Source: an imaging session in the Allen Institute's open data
# What visual cortex does between pictures

A mouse that must notice when one flashed picture is replaced by another has to bridge the blank between them. In this mouse, primary visual cortex (V1) filled that half second with an orderly sequence. Cells about 250 µm down gave a short burst as the picture vanished. Activity then dipped, slightly in the upper planes and markedly at the greatest depths imaged. Out of that hush a further set of cells climbed, and which of them climbed depended on the picture just seen. At the end of the blank, these cells and the fading responses of others still identified that picture, out of eight, 86% of the time.

This looks like an expectation or a memory held for the task, but several results point to something plainer. The activity appeared after a single showing, it outlasted the mouse's interest in the task, and it was no less accurate before misses than before successes. It probably reflects a circuit recovering from each picture in a way particular to that picture.

## The circuit and the experiment

Signals from the eye reach V1 through the thalamus, which drives mainly layer 4 and the bottom of layer 3. Activity spreads from there to the layers above and below. Layer 1, at the surface, holds a few inhibitory neurons among fibres arriving from distant parts of the brain.

This four-month-old male made a calcium indicator, jGCaMP8s, in excitatory and inhibitory neurons alike, tethered to ribosomes to keep it in the cell body. The two classes cannot be told apart here. A two-photon microscope followed 1,469 neurons for an hour, in eight planes from 37 to 327 µm deep, within a column 400 µm wide. Each cell was sampled 9.5 times a second. Because flashes fell at varying points in the scan, averages resolve finer timing. Activity is given as percent change in fluorescence.

The mouse was at the stage of training that introduces natural photographs. A picture appeared for 250 ms, followed by 500 ms of grey, and repeated until another of the eight replaced it. Licking after a change earned water. There were 4,803 flashes and 223 changes. For 35 minutes the mouse worked, catching 59 of 74 scored changes with a typical reaction time of 0.4 s, though it also licked at 26% of repeats. Then it largely gave up, catching 18 of 137.

Screen light reached the detector, shifting the signal by up to 2–3% while a picture was on, about as much as the average response. It was subtracted, and it served as a clock for the pictures. Glow from neighbouring cells is a second hazard, so key results were also measured with all local background removed, a deliberately severe correction.

## A fast band marks both the start and the end of a picture

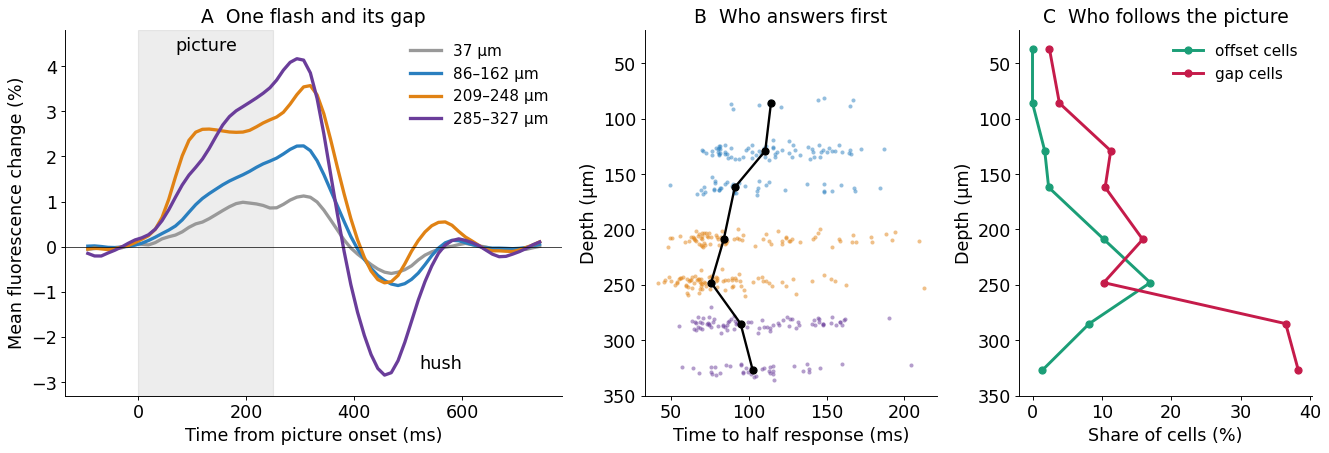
The response began in the middle of the imaged column (panel B; black points are medians). Among strongly driven cells, those at 248 µm reached half their response in a median of 76 ms. Cells at 129 µm took 111 ms, and cells at 327 µm took 103 ms. The 129 and 248 µm planes were scanned at the same instant, so their 35 ms difference cannot come from scan order. The middle band still led when cells were matched for response size or compared picture by picture.

The same band reported the picture's disappearance. Eighty-eight offset cells, whose fluorescence jumped by more than 8% when a picture went off, peaked about 95 ms after it did so. They made up 17% of cells at 248 µm, 10% at 209 µm and 8% at 285 µm, but only 1–2% at 129, 162 and 327 µm (panel C). Their bursts were seldom the tail of an earlier response. In only 7% of cases had the same picture clearly excited the cell while it was on.

Short delays and sharp responses to both edges of a stimulus are what direct thalamic input should produce. For an offset cell, the return to grey probably supplies the local brightening or darkening that it prefers. The surprise is the depth, since 250 µm would usually be called layer 3. Either these are deep layer 3 cells with strong thalamic input, or the cortex is thin or compressed under this window and the band is layer 4. In that case the deepest plane may approach layer 5. No anatomy was available to decide.

## A hush follows each picture

Population activity peaked about 50 ms after the picture ended. It then fell below its pre-flash level, reaching a minimum 205–230 ms after the picture's end (panel A above). The dip was 2.8% in the two deepest planes and less than 1% above them. It was statistically reliable in 84% of cells at 327 µm, against 23–29% in each plane from 37 to 248 µm. With all local background removed, 55% of the deepest cells still showed it.

At 327 µm the hush lay about 5 percentage points below the level seen during brief periods of uninterrupted grey before and after the task. There, at least, ongoing firing seems to have been interrupted. Fatigue is an unlikely cause. One picture barely raised mean activity, by 0.3%, yet was followed by a dip of 1.4%. Brain movement is also unlikely, because the hush was deepest when the mouse sat still.

The likely cause is a wave of inhibition, or a pause in thalamic drive, set off by the picture's end. Deep cells may show it best because they fire more between stimuli and so have more to lose.

## Gap cells climb out of the hush, each after its own pictures

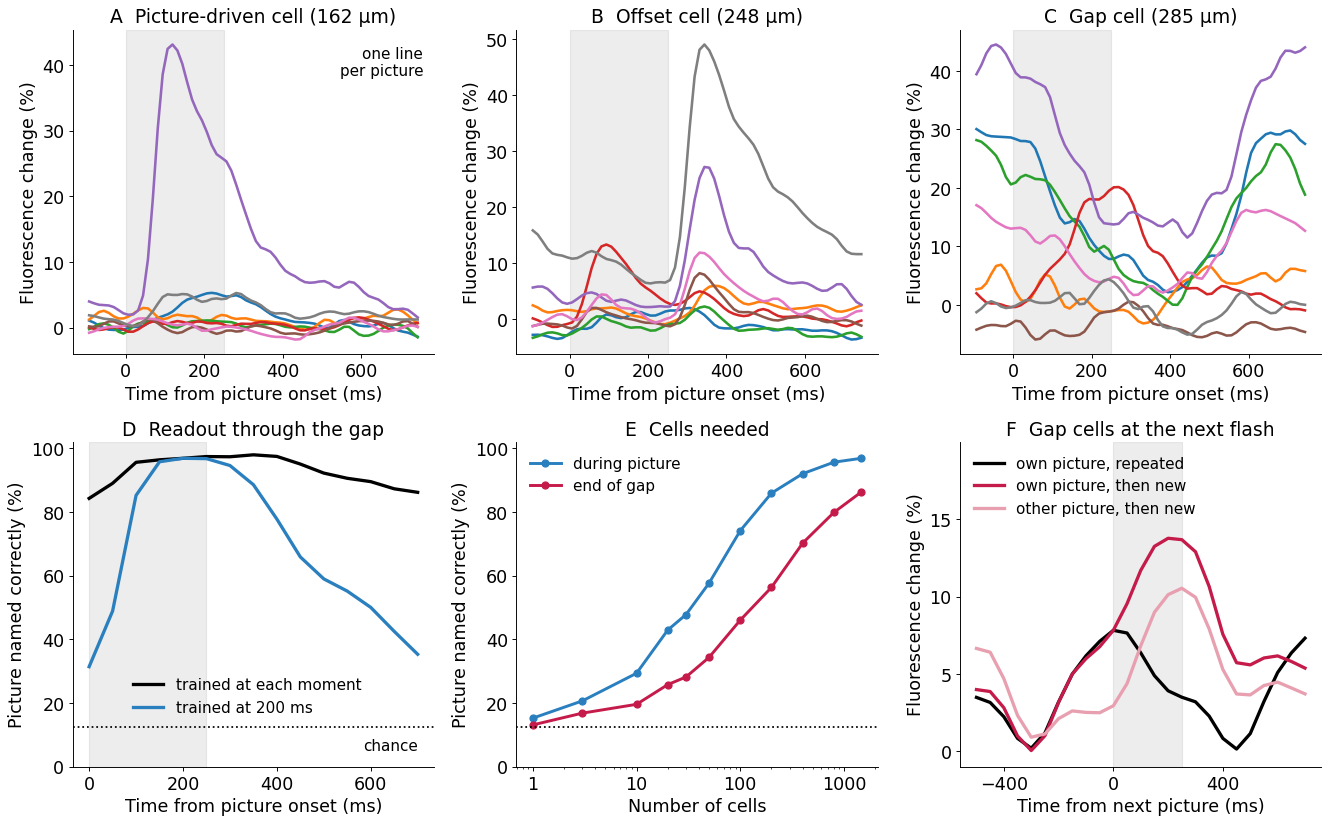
The top row shows three clear examples: a cell driven by one picture, an offset cell and a gap cell. Gap cells rose by more than 5% between the hush and the end of the grey period, then fell when the same picture returned. There were 237 of them, 16% of the population. With flash times randomised, no more than three cells qualified. They made up 37% of cells in the two deepest planes and 11% above, or 31% and 9% with all background removed.

The typical gap cell did this after one or two of the eight pictures. In trials not used to pick the cells, the climb averaged 7.8% after a cell's own pictures and 1.9% after the others. Gap cells were not simply cells that dislike pictures: 70% were excited by some other picture in the set.

The population carried the picture's identity across the whole blank (panel D). A linear readout of a single imaging frame, tested on separate stretches of the session, named the picture 97% of the time while it was on. About 440 ms after it had gone, the figure was 86%, where chance is 12.5%. It was about 70% in the first twelve minutes and about 90% thereafter. With all background removed, the overall figures were 93% during the picture and 67% late in the gap.

Much of the late pattern was an echo of the early one, probably including lingering indicator signal. The two patterns correlated at 0.5. A readout trained during the picture scored 35% late in the gap (blue line), but about 70% once allowance was made for the weaker overall signal. A lingering signal cannot climb, however, so gap cells add something new. Alone they supported 72% correct, against 53% for an equal number of other cells taken at random and 74% for the most strongly picture-driven ones. Without any gap cells, the population still reached 82%.

Earlier work on this task found ramps between familiar pictures in VIP interneurons, a class that inhibits other inhibitory cells, and rarely in layer 2/3 excitatory cells (Garrett et al., 2020, eLife). Some gap cells may be VIP cells. Their abundance at depth makes that unlikely for most, since VIP cells are a small minority concentrated in the upper layers.

## The gap activity behaves more like recovery than prediction

At the next flash, gap cells seemed to test an expectation (panel F). If their own picture returned, they dropped to 3.6%. If a different picture came, they rose to 12.9%. That resembles a prediction-error signal.

Much of the difference, however, did not need the cell's own picture to have come first. The same cells reached 9.5% when the same new pictures followed some other picture. The remaining 3.4 percentage points were real, about ten times the scatter obtained by shuffling the preceding picture. Yet they were no larger than the head start of 4.2 points that the cells already had at the end of the gap. Cells that simply kept firing would produce this, though a small error signal cannot be excluded.

Nor was the activity an expectation built up over repeats. In the first gap after a new picture, cells already climbed 7% after their own pictures and under 1% after others, and the readout was 84% correct.

Two results weigh against a memory maintained for the task. First, the climb was about the same while the mouse worked (9.2%) as after it gave up (8.7%). Second, the readout was correct before 91% of caught changes and 90% of missed ones, and the two were also alike within the working period. One result leans the other way: the readout was wrong before 23% of mistaken licks at repeats, against 14% of repeats correctly ignored. Movement, time in the session and related factors explained about half of that difference, and the remainder was marginal.

At the top of their climb, gap cells were roughly as active as during uninterrupted grey. My best guess is that they fire spontaneously, that pictures suppress them, and that the pace of their recovery depends on which inputs each picture has adapted. An afterimage inherited from the retina could do the same. Such a trace would be available to the rest of the brain whether or not the mouse used it.

## Large responses are rare, but a few hundred cells suffice

Averaged over hundreds of flashes, 86% of cells responded to at least one picture, or 61% with all background removed. Single flashes looked very different. Large calcium transients, those exceeding four times the noise (a rise of nearly 40%), occurred 2.2 times a minute in the median cell and fell to half height in 0.1–0.2 s. Only 2.5% of cells gave one to a much-repeated picture, and 4.5% to a change. The median cell gave one on 5% of showings of its best picture. Just 33 cells did so more than half the time. These transients are probably bursts, and many single spikes will have gone uncounted.

Pooled together, the cells identified single flashes well (panel E). During the picture, 30 randomly chosen cells named it 48% of the time, 100 cells 74% and 400 cells 92%. At the end of the gap, the same accuracy took three to four times as many cells. Recording noise made up roughly half of a typical cell's variation from flash to flash, so the brain may need fewer. The likely basis is that many cells receive weak, selective input that only occasionally pushes them into a burst.

## The cortex kept signalling changes after the mouse stopped reporting them

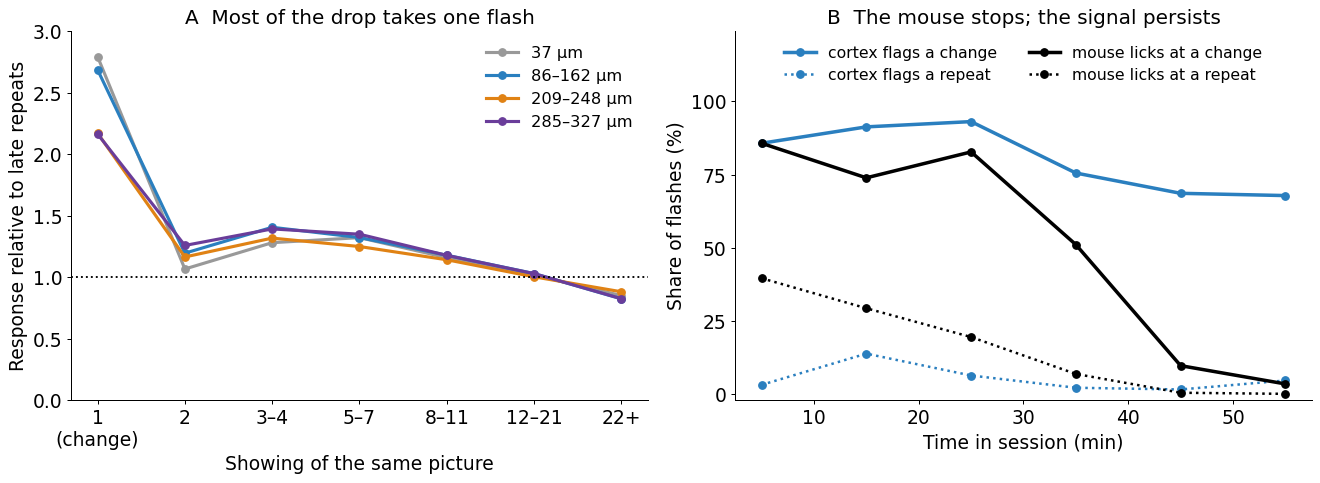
A new picture evoked 2.3 times the response that the same picture evoked from its seventh showing onward. Most of the excess was gone by the second showing (panel A). The slower decline after that came mostly from a rise in activity between flashes, against which each response is measured. The level reached during the picture barely changed.

The ratio was 2.7 at 86–162 µm and 2.2 in the fast band. The upper layers may add adaptation of their own, although the deepest cells, which also responded late, stayed at 2.2. The extra activity was widely spread. Cells that responded strongly to a picture's repeats, about 4% of the population, supplied only about a fifth of it.

This fits the proposal that mice solve the task through adaptation, with depressed synapses holding the record of the last picture (Hu et al., 2021, PLoS Computational Biology). The gap activity may be a visible side of the same adapted state.

The change was legible within 260 ms, well before the typical lick. A readout set to flag 5% of repeats overall flagged 66 of the 77 changes the mouse caught. It also flagged 14 of the 15 that the mouse missed while working, and 81 of the 119 missed after it gave up (panel B). The signal did weaken late in the session, when the change response was 17% smaller. Early changes followed longer runs of repeats, but run length and movement explained only about a third of the decline. What remained was clear at 86–162 µm and not reliable in the fast band.

Mistaken licks were not, for the most part, false sightings in this patch of V1. The readout flagged fewer than one in ten of the repeats that drew a lick, little more than the 6% of those that did not. While the picture was on, the whole population ranked a lick trial above a no-lick trial only 55–58% of the time, where 50% is chance. That rose to 78% once licking was under way. My guess is that both kinds of error arose mainly downstream, from impulsiveness early in the session and satiety later.

## Movement softens the hush and recruits layer 1

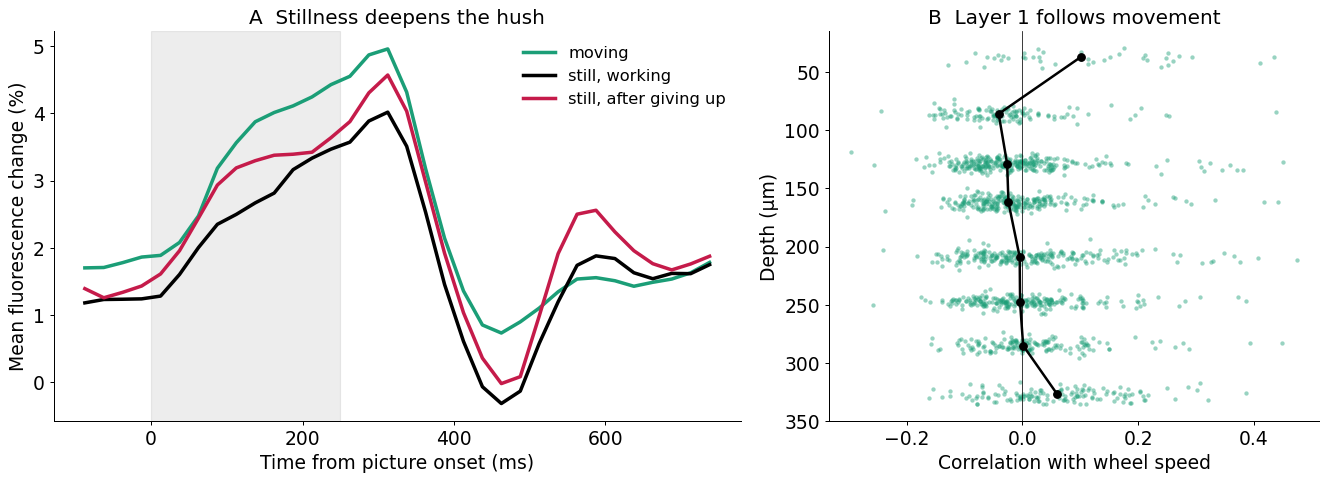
The mouse shuffled rather than ran, with a median speed near 1 cm/s. Even this altered the gap (panel A). The hush was 1.5% deep when the mouse was still and 1.0% when it moved faster than 2 cm/s. The recovery just afterwards was three times larger in stillness. Activity then overshot into a second peak, about 275 ms after the first, which was largest once the mouse had given up.

That spacing corresponds to 3.6 cycles a second. Visual stimuli are known to trigger 3–5 Hz oscillations in mouse V1 (Einstein et al., 2017, Journal of Neuroscience), and this rhythm has been tied to the loop between thalamus and cortex (Nestvogel and McCormick, 2022, Neuron). The hush and rebound may be one cycle of it, damped by arousal. This is a guess, since the next flash always arrived before a sustained rhythm could be seen.

The 41 cells at 37 µm, which by their position should be inhibitory layer 1 neurons, were among the least visual and were the most tied to movement (panel B). Only about half responded to any picture. Twenty-one became reliably more active with wheel speed, and three less. Just beneath them, at 86 µm, the balance was reversed: 9% of cells rose with movement and 29% fell. It turned positive again deeper down, and at 327 µm 40% rose.

Several layer 1 inhibitory types are known to be more active during running (Bugeon et al., 2022, Nature), and layer 1 neurons can inhibit the uppermost dendrites of pyramidal cells. They could therefore account for the fall just below them. But that fall was tiny, about 0.2% in the median cell, and the surrounding tissue dimmed too, so blood flow or slight brain movement could also contribute.

## What remains open

These results come from one column of one mouse on one day. Pupil size and eye position were not available, so arousal is inferred from movement and licking. Giving up coincided with the passage of time, although the imaged planes drifted by no more than 1.5 µm. Gap cells were easiest to detect in the bright centre of the field, so their share is approximate.

The main question is whether the gap sequence owes anything to learning. If it is passive recovery, an untrained mouse should show the same burst, hush and picture-specific climb, and a longer blank should let the pattern fade. If training has shaped it, the climb should follow the learned timing of the flashes. Molecular identification of the deep gap cells would also show whether this trace of the last picture is carried by excitation or by inhibition.

